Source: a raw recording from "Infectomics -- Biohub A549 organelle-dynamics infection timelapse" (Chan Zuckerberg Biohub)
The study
Live A549 human lung adenocarcinoma cells carrying fluorescent organelle reporters are filmed in 3D on Mantis, a label-free and light-sheet microscope, with or without virus, to follow organelle dynamics during infection.

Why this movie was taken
It is one of six fields of well C2 (Zika virus, MOI 5) with this marker; six uninfected fields come from well C1. Fields of one well can overlap. Nobody chose it for what it shows, and it may be uneventful. Top: fluorescence, green = G3BP1 (cytosolic; gathers in stress granules), magenta = mCherry viral infection sensor. From general knowledge, not the record, such sensors are anchored in the endoplasmic reticulum and move to the nucleus when cut by the viral protease. Bottom: label-free phase of the same field, one plane. 66 frames, 10 min apart, 3 to 13.83 h after infection (taking the archive's time as that of the first frame); 0.187 µm per pixel. Fluorescence is a projection that may miss part of the cells' depth, shown at gamma 0.7; the brightest parts can saturate. Bleaching, drift and focus are uncorrected, and phase detail may not hold throughout.

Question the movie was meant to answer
Do the distributions of G3BP1 and of the sensor, or cell shape, change over these hours, and in which cells?

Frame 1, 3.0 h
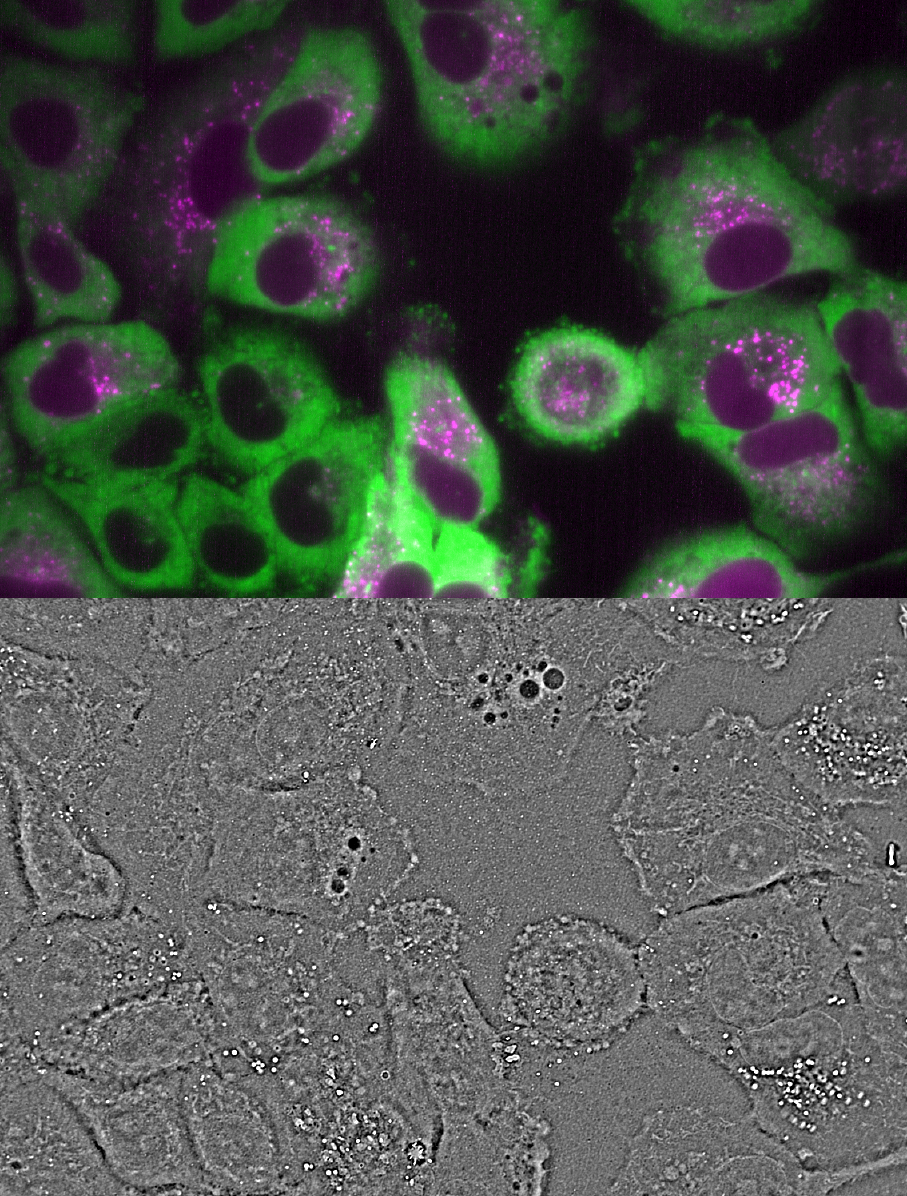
These A549 lung epithelial cells received Zika virus at MOI 5 three hours ago, so most cells probably met virus, though nothing here yet shows which are infected. G3BP1 is an RNA-binding protein that normally stays dispersed in the cytosol. When translation stalls and untranslated mRNA accumulates, it condenses with that mRNA into stress granules, a response that Zika and other flaviviruses are known to dampen (PMC6613768). The sensor should be ER-anchored until the viral protease, made from the translated viral polyprotein, cuts it and lets mCherry enter the nucleus. The movie therefore asks whether infection progresses and whether cells answer with stress.

At present the cells look unstressed: G3BP1 fills the cytoplasm smoothly and is excluded from nuclei, with no granules, although its level varies between cells. The sensor sits mainly in juxtanuclear puncta over a weak cytoplasmic and nuclear-rim signal, perhaps because mCherry collects in lysosomes or aggregates. Many nuclei also carry a weak diffuse signal, mostly no brighter than the surrounding cytoplasm. Uninfected cells show the same, so it is a baseline, and a rise matters more than its presence. Several cells at lower left have almost no sensor and will report infection poorly.

Most cells are spread and adherent. One is round, covered in short surface protrusions and without a clear nuclear outline. Uninfected cells at this hour include similar ones, so it is probably a loosely attached cell still spreading, though mitosis or early death is possible. Another holds large vacuole-like bodies that exclude G3BP1.

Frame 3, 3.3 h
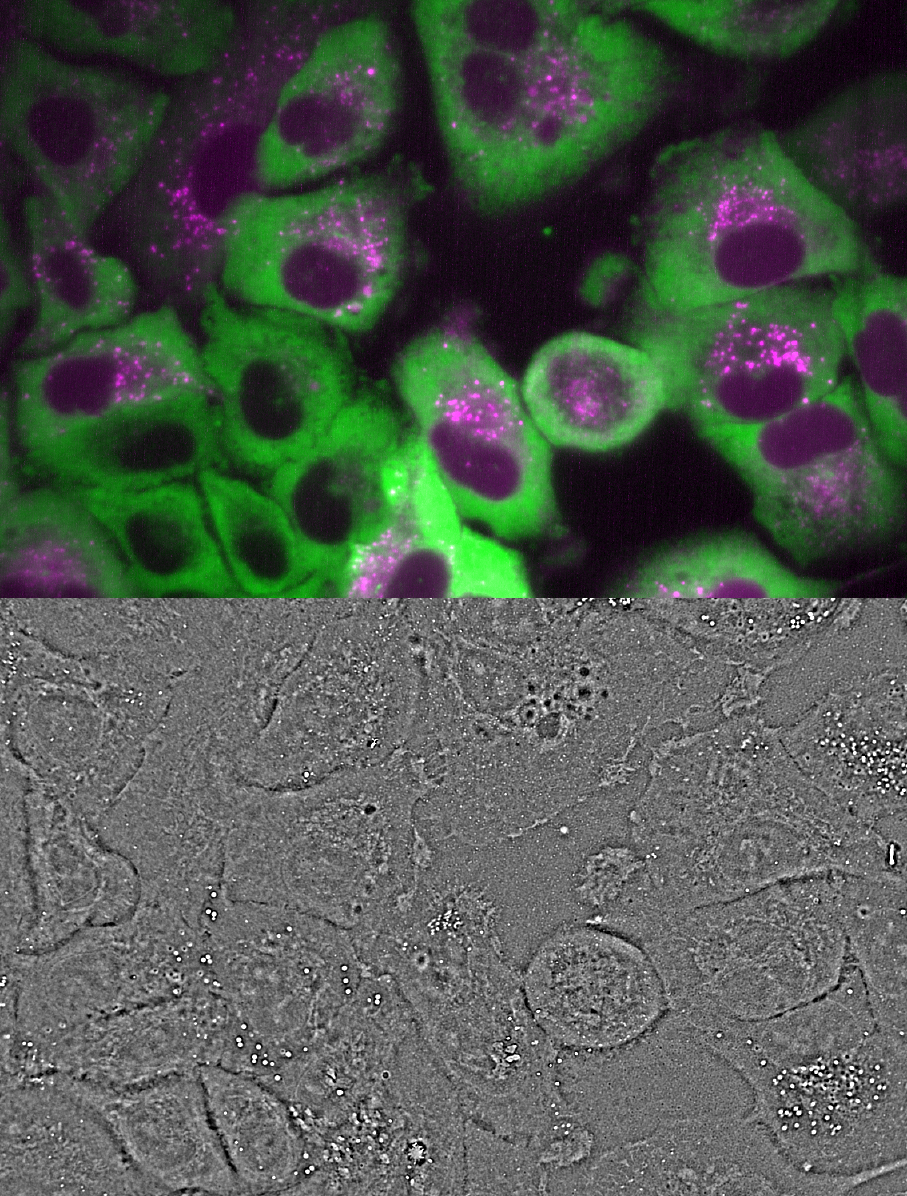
The cells are actively ruffling and taking up fluid, with no sign yet of an infection or stress response. Ruffles appear and move along the free edges between frames. The bodies that exclude G3BP1 in the upper cell break up or shrink into smaller ones over 20 min, and those in the cell to its left almost vanish. That timescale fits macropinosomes, which form from ruffles and lose volume as they mature, better than stable vacuoles. KRAS-mutant A549 cells are known for this uptake, and uninfected cells filmed alongside also hold round G3BP1-excluding bodies, so it need not be viral.

The round cell has lost its surface protrusions and become smooth-edged, while the elongated cell beside it has widened to touch it. Loss of protrusions fits a cell flattening onto its substrate at least as well as entry into mitosis: no chromosome plate or cleavage is visible.

G3BP1 stays diffuse, without granules. The sensor remains in mobile juxtanuclear puncta, and its nuclear signal shows no clear rise.

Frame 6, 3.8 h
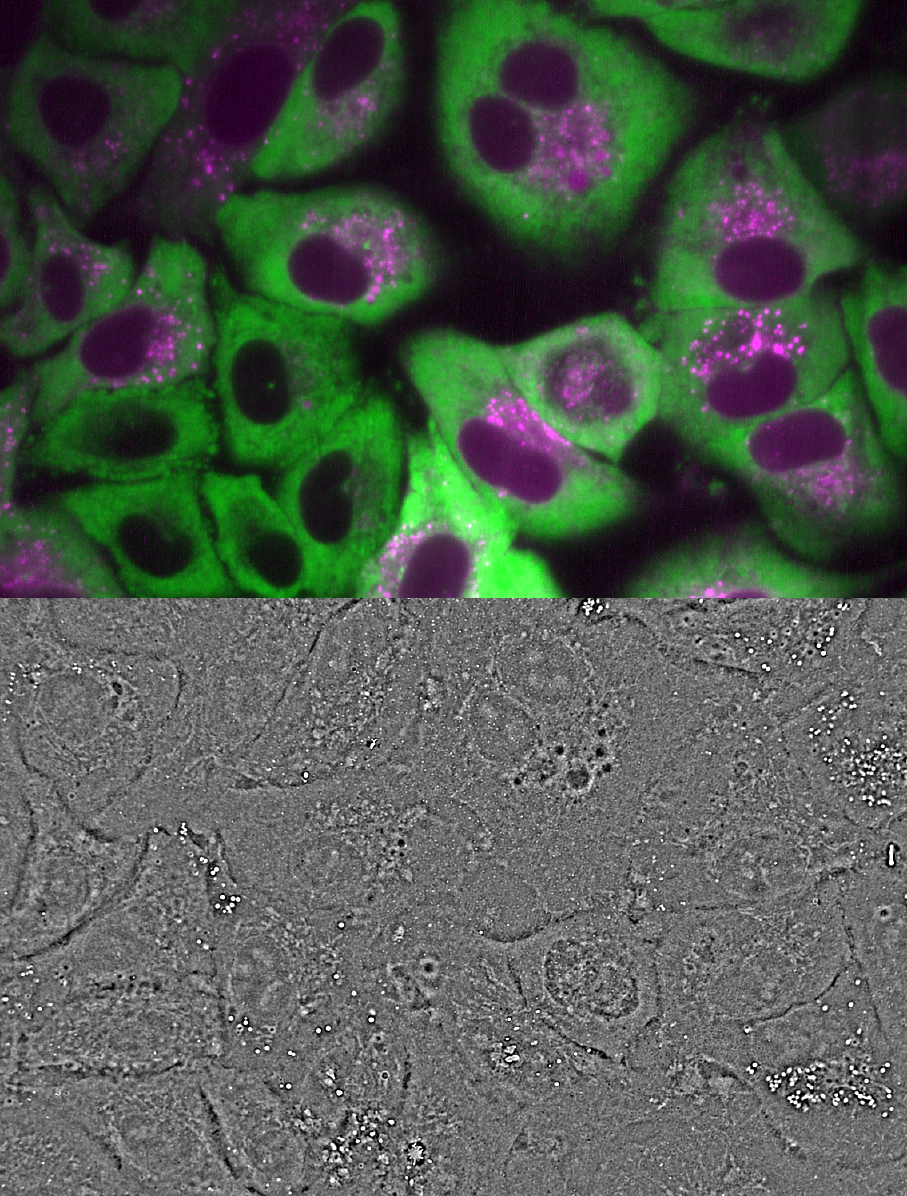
The round cell is re-spreading without dividing. Between 3.5 and 3.8 h it becomes angular and lays a clear margin of cytoplasm against its neighbours, around a still granular, rounded centre. That argues against mitotic entry; it was probably a loosely attached or newly settling cell, though a division finished before filming is possible. The elongated cell beside it withdraws its upper tuft and extends along its underside, as a migrating cell would.

In the binucleate upper cell, several large vacuoles persist and now carry diffuse sensor. mCherry resists acid and proteolysis, so they are probably endolysosomes, perhaps fed by macropinosomes, which supports lysosomal sensor puncta. Not all of these bodies are as short-lived as my last note suggested.

G3BP1 stays smooth apart from isolated specks, one over a nucleus, so there is no stress-granule response. Nuclei look crisper, probably from a focus change, without a convincing rise in nuclear sensor, so viral protease activity remains undetected.

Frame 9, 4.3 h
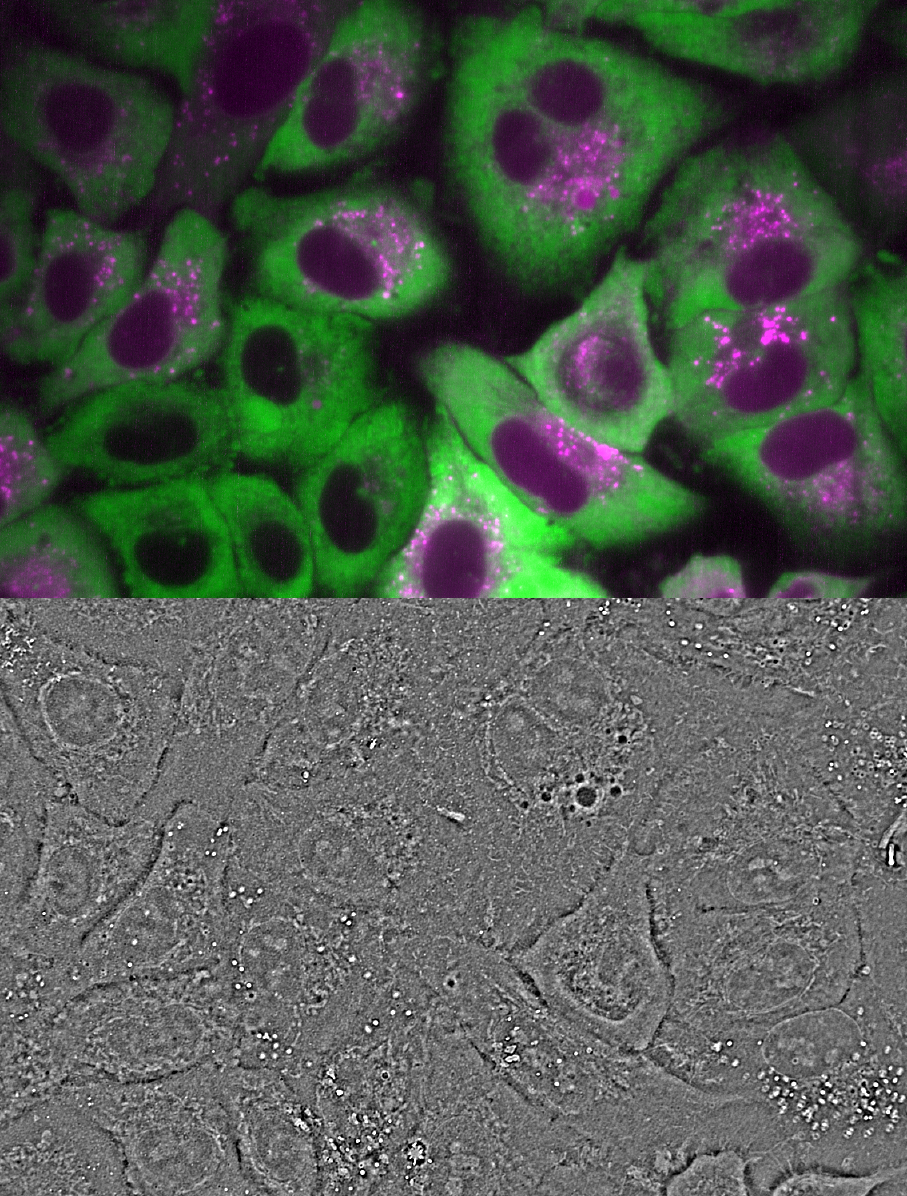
The formerly round cell is now polarising: between 3.8 and 4.3 h it becomes triangular and draws a pointed process up into the cell-free gap, its sides turning concave as they come under tension between anchored corners. Its interior lags behind. Organelles still crowd a rounded central zone, but by 4.2 h the sensor there has gathered into a crescent at one side, probably as vesicles collect beside the nucleus. This continued spreading, again without a cleavage furrow, fits recovery of adhesion rather than death.

In the binucleate cell, the largest vacuole persists through all four frames and stays filled with sensor, which strengthens the endolysosome reading. Sensor puncta elsewhere regroup around nuclei, as motile lysosomes would.

One low-sensor cell gains a smooth G3BP1 patch about 5 µm wide from 4.0 h. It is too large and soft for a stress granule and is probably a thicker fold or bleb of cytoplasm. Elsewhere G3BP1 stays dispersed, and nuclear sensor does not clearly rise, so neither stress nor protease activity is detected.

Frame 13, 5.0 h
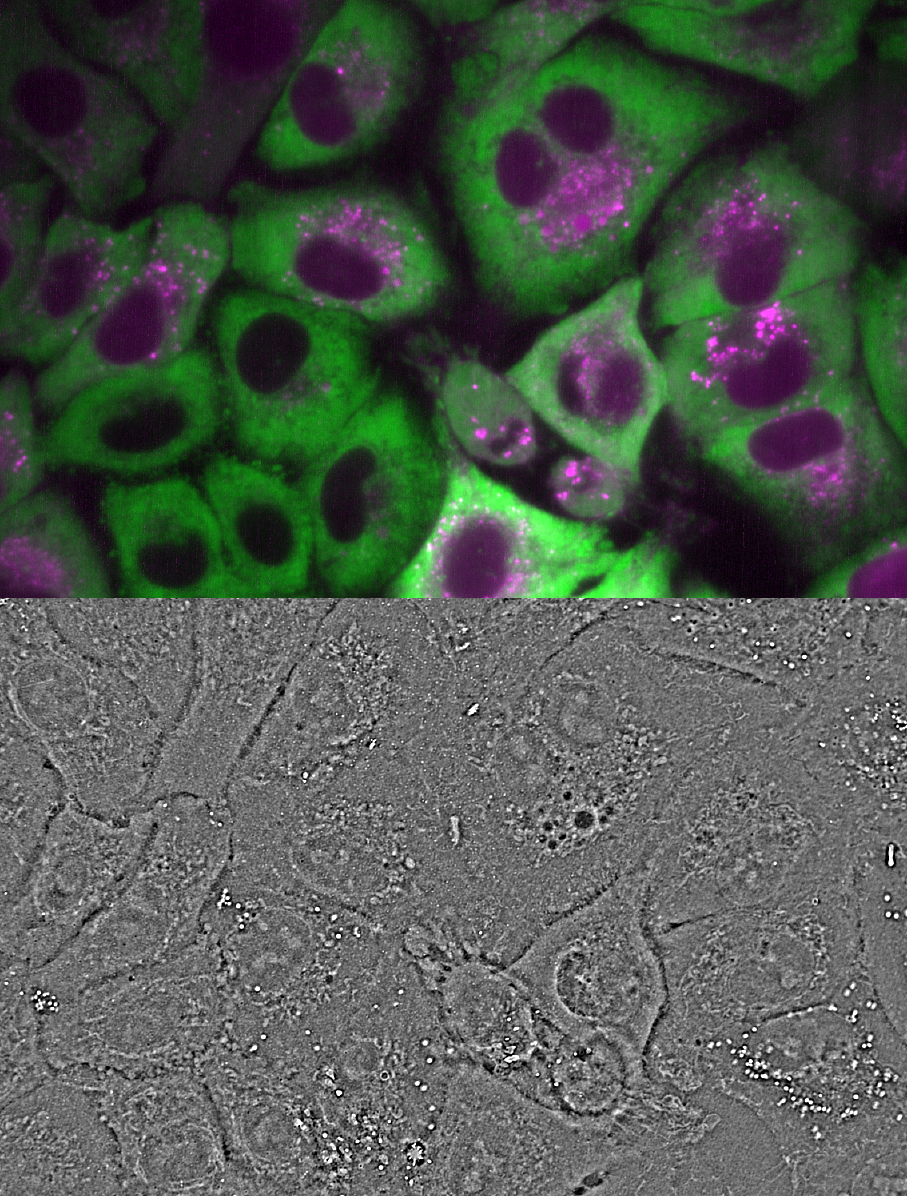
The elongated cell is probably dividing. Through 4.7 h it keeps one large oval nucleus and spread cytoplasm. By 4.8 h it has contracted into a narrow spindle, its diffuse nuclear sensor has dispersed, and two dark compartments that exclude both G3BP1 and sensor flank a dense sensor cluster where the nucleus lay. By 5.0 h it has split into two rounded bodies, each holding a small dark compartment and a share of the sensor clusters, with fine retraction fibres at the outer ends. Nuclear-envelope breakdown would release the soluble sensor, and separated chromosomes would give one dark compartment per body. No rounded metaphase cell is caught, so it either passed between frames or this cell divides without full rounding. Apoptotic fragmentation could also produce two bodies, but an even split without G3BP1-filled blebs makes it less likely.

The diffuse nuclear sensor did not rise beforehand, so nothing here points to viral protease. G3BP1 dims in both bodies without forming stress granules, and neighbours remain spread with diffuse G3BP1, including the triangular cell alongside.

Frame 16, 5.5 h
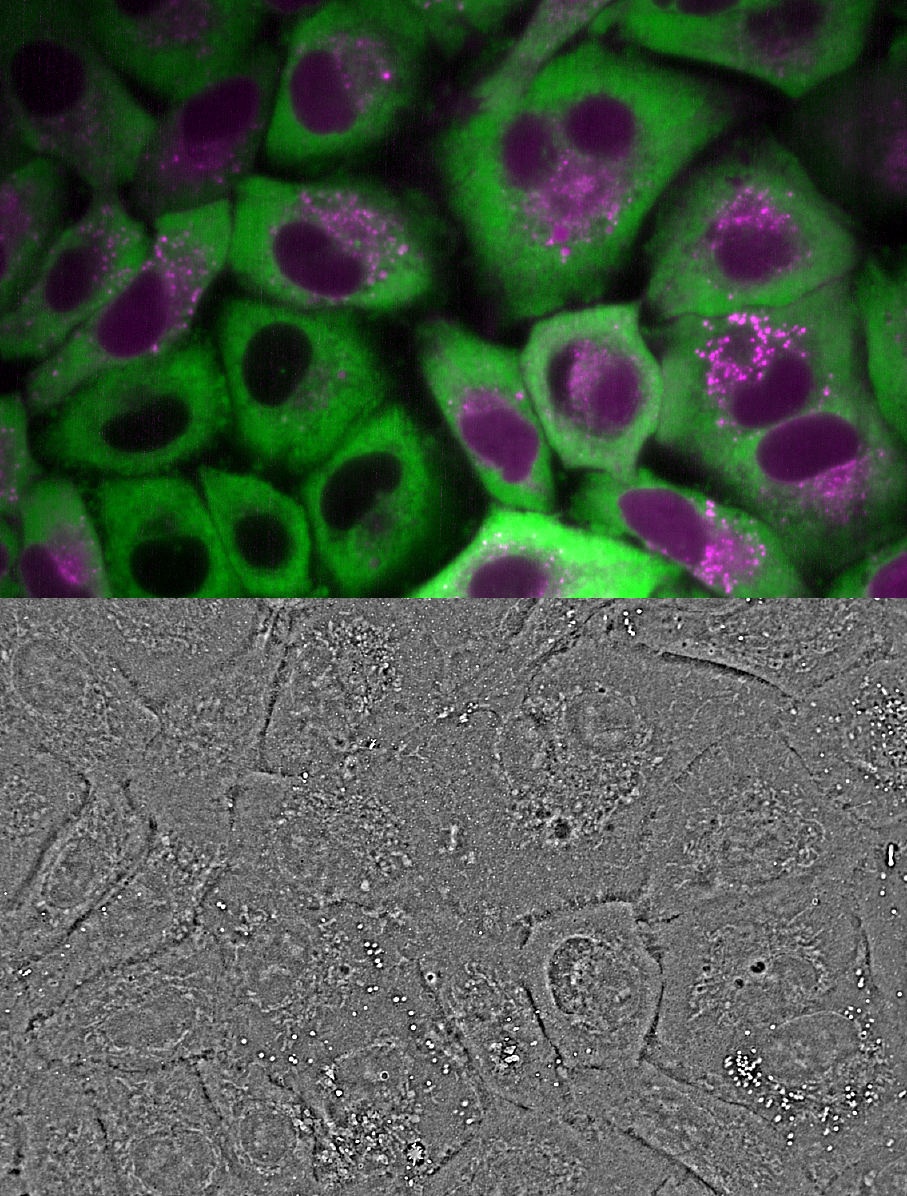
The elongated cell has completed division: the two rounded bodies of 5.0 h were its daughters in late mitosis. By 5.2 h both have flattened and elongated, each with a nucleus. By 5.5 h the nuclei are large and smooth-sided apart from some scalloping, and the cells have spread into the space around the formerly triangular cell, which is now polygonal.

Diffuse sensor refills both nuclei within about 10 min of their reappearance, as import through new nuclear envelopes would do, and reaches roughly the mother's level. That implies a soluble, nuclear-targeted mCherry pool already present before division, so it is not evidence of new protease activity. The lower daughter holds more of the bright sensor puncta, suggesting uneven inheritance of probable lysosomes.

G3BP1 is again clearly diffuse in both daughters, and no cell forms stress granules. Nuclear sensor elsewhere shows no convincing rise, so infection remains undetected and division continues.

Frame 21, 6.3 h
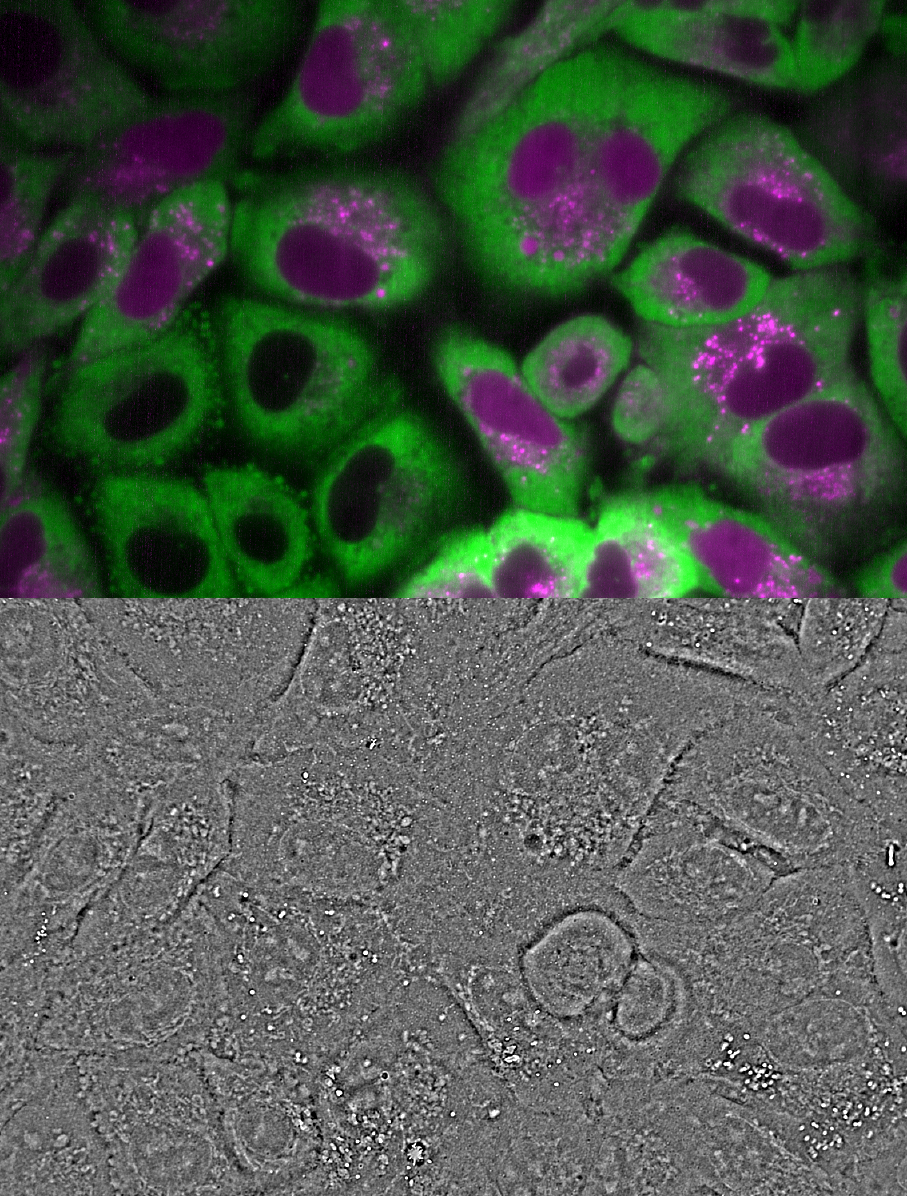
The sensor is moving into the nuclei of some interphase cells, the first sign of viral protease activity. Both nuclei of the binucleate cell roughly double in diffuse sensor from 5.5 to 6.3 h, and the left-hand cell's rises about 1.6-fold, while low-sensor nuclei and the large cell at lower right stay flat. Because only some cells brighten, exposure or focus is an unlikely cause; gradual cleavage of ER-anchored sensor would explain it.

Cells keep cycling, so whatever virus is present has not blocked mitosis. The right-hand cell above the close pair shows a chromosome plate at 5.8 h, as a bar that excludes G3BP1 and sensor. By 6.0 h it has two daughters, and by 6.2 h sensor refills their nuclei. The G3BP1-rich cell at the lower edge does the same, from a plate at 5.7 h. That rapid refilling is post-mitotic import and does not need protease.

The polygonal cell becomes a smooth sphere without a nuclear outline at 6.2 h and two unequal bodies at 6.3 h. Asymmetric mitosis is likeliest, but only the larger body shows a clear nucleus, so blebbing remains possible. G3BP1 specks fringe the low-sensor cells, probably small edge protrusions rather than stress granules.

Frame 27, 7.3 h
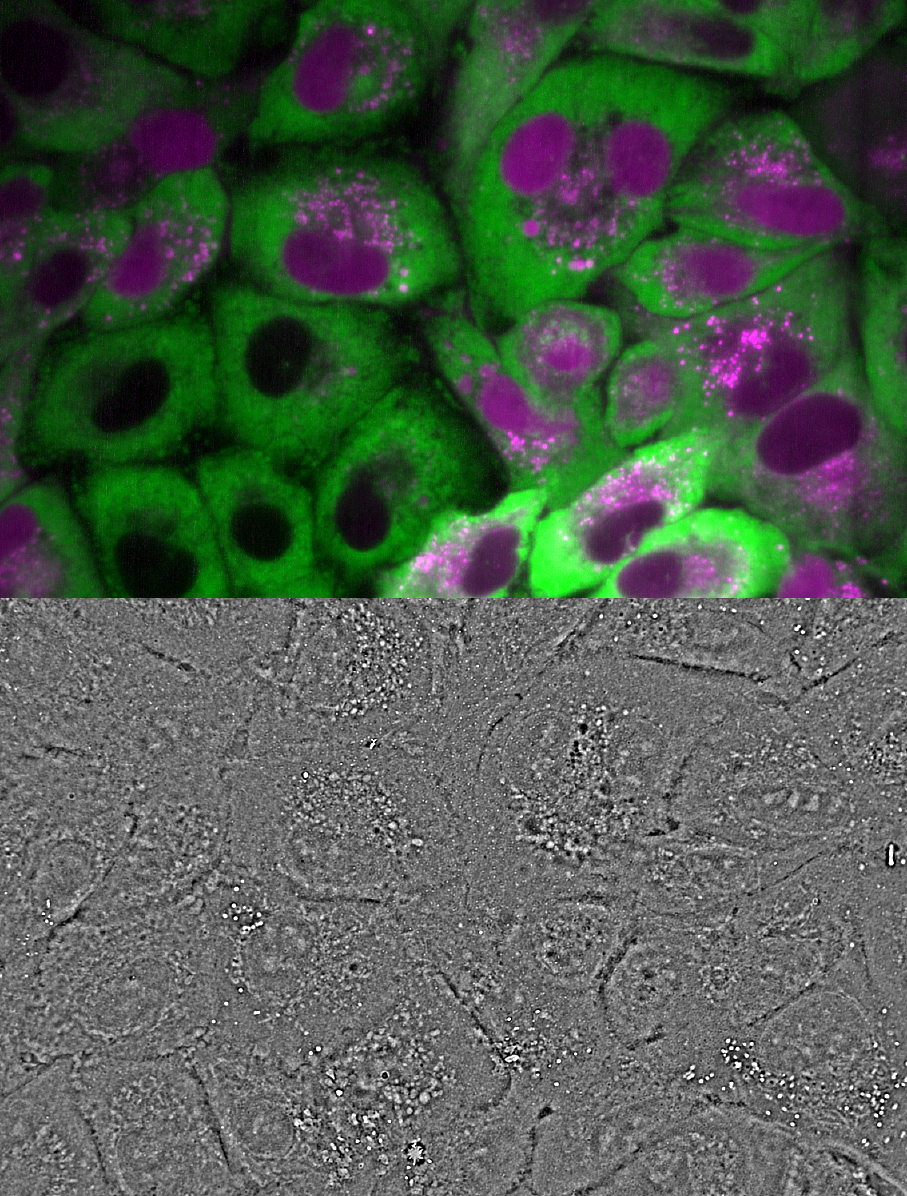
Sensor continues to move into nuclei in a subset of cells, as expected if viral protease keeps releasing it. Between 6.3 and 7.3 h the left-hand, binucleate and large cell beside it gain about 1.2- to 1.6-fold, and the upper-right cell also brightens, whereas the large lower-right cell and the low-sensor cell in the middle do not change. Such asynchrony fits cells reaching protease expression at different times after entry.

The polygonal cell did divide: both unequal bodies behave as living daughters, which argues against blebbing or death. By 6.5 h the smaller one has a rounded, sensor-filled nucleus. Both then flatten into angular cells wedged among their neighbours within about 20-30 min. The larger daughter's nuclear signal is still compact and uneven at 7.3 h, perhaps because organelles partly cover it. Unequal size may reflect an off-centre spindle in the crowded layer.

The G3BP1-rich cells at the lower edge migrate into the open space. One sends a pointed process toward the new daughters at 6.8-7.0 h, and its body and nucleus follow by 7.3 h, as in protrusion-led crawling. The G3BP1 specks fringing the low-sensor cells have largely gone while their cytoplasm stays smooth, which fits retracted edge protrusions rather than stress granules.

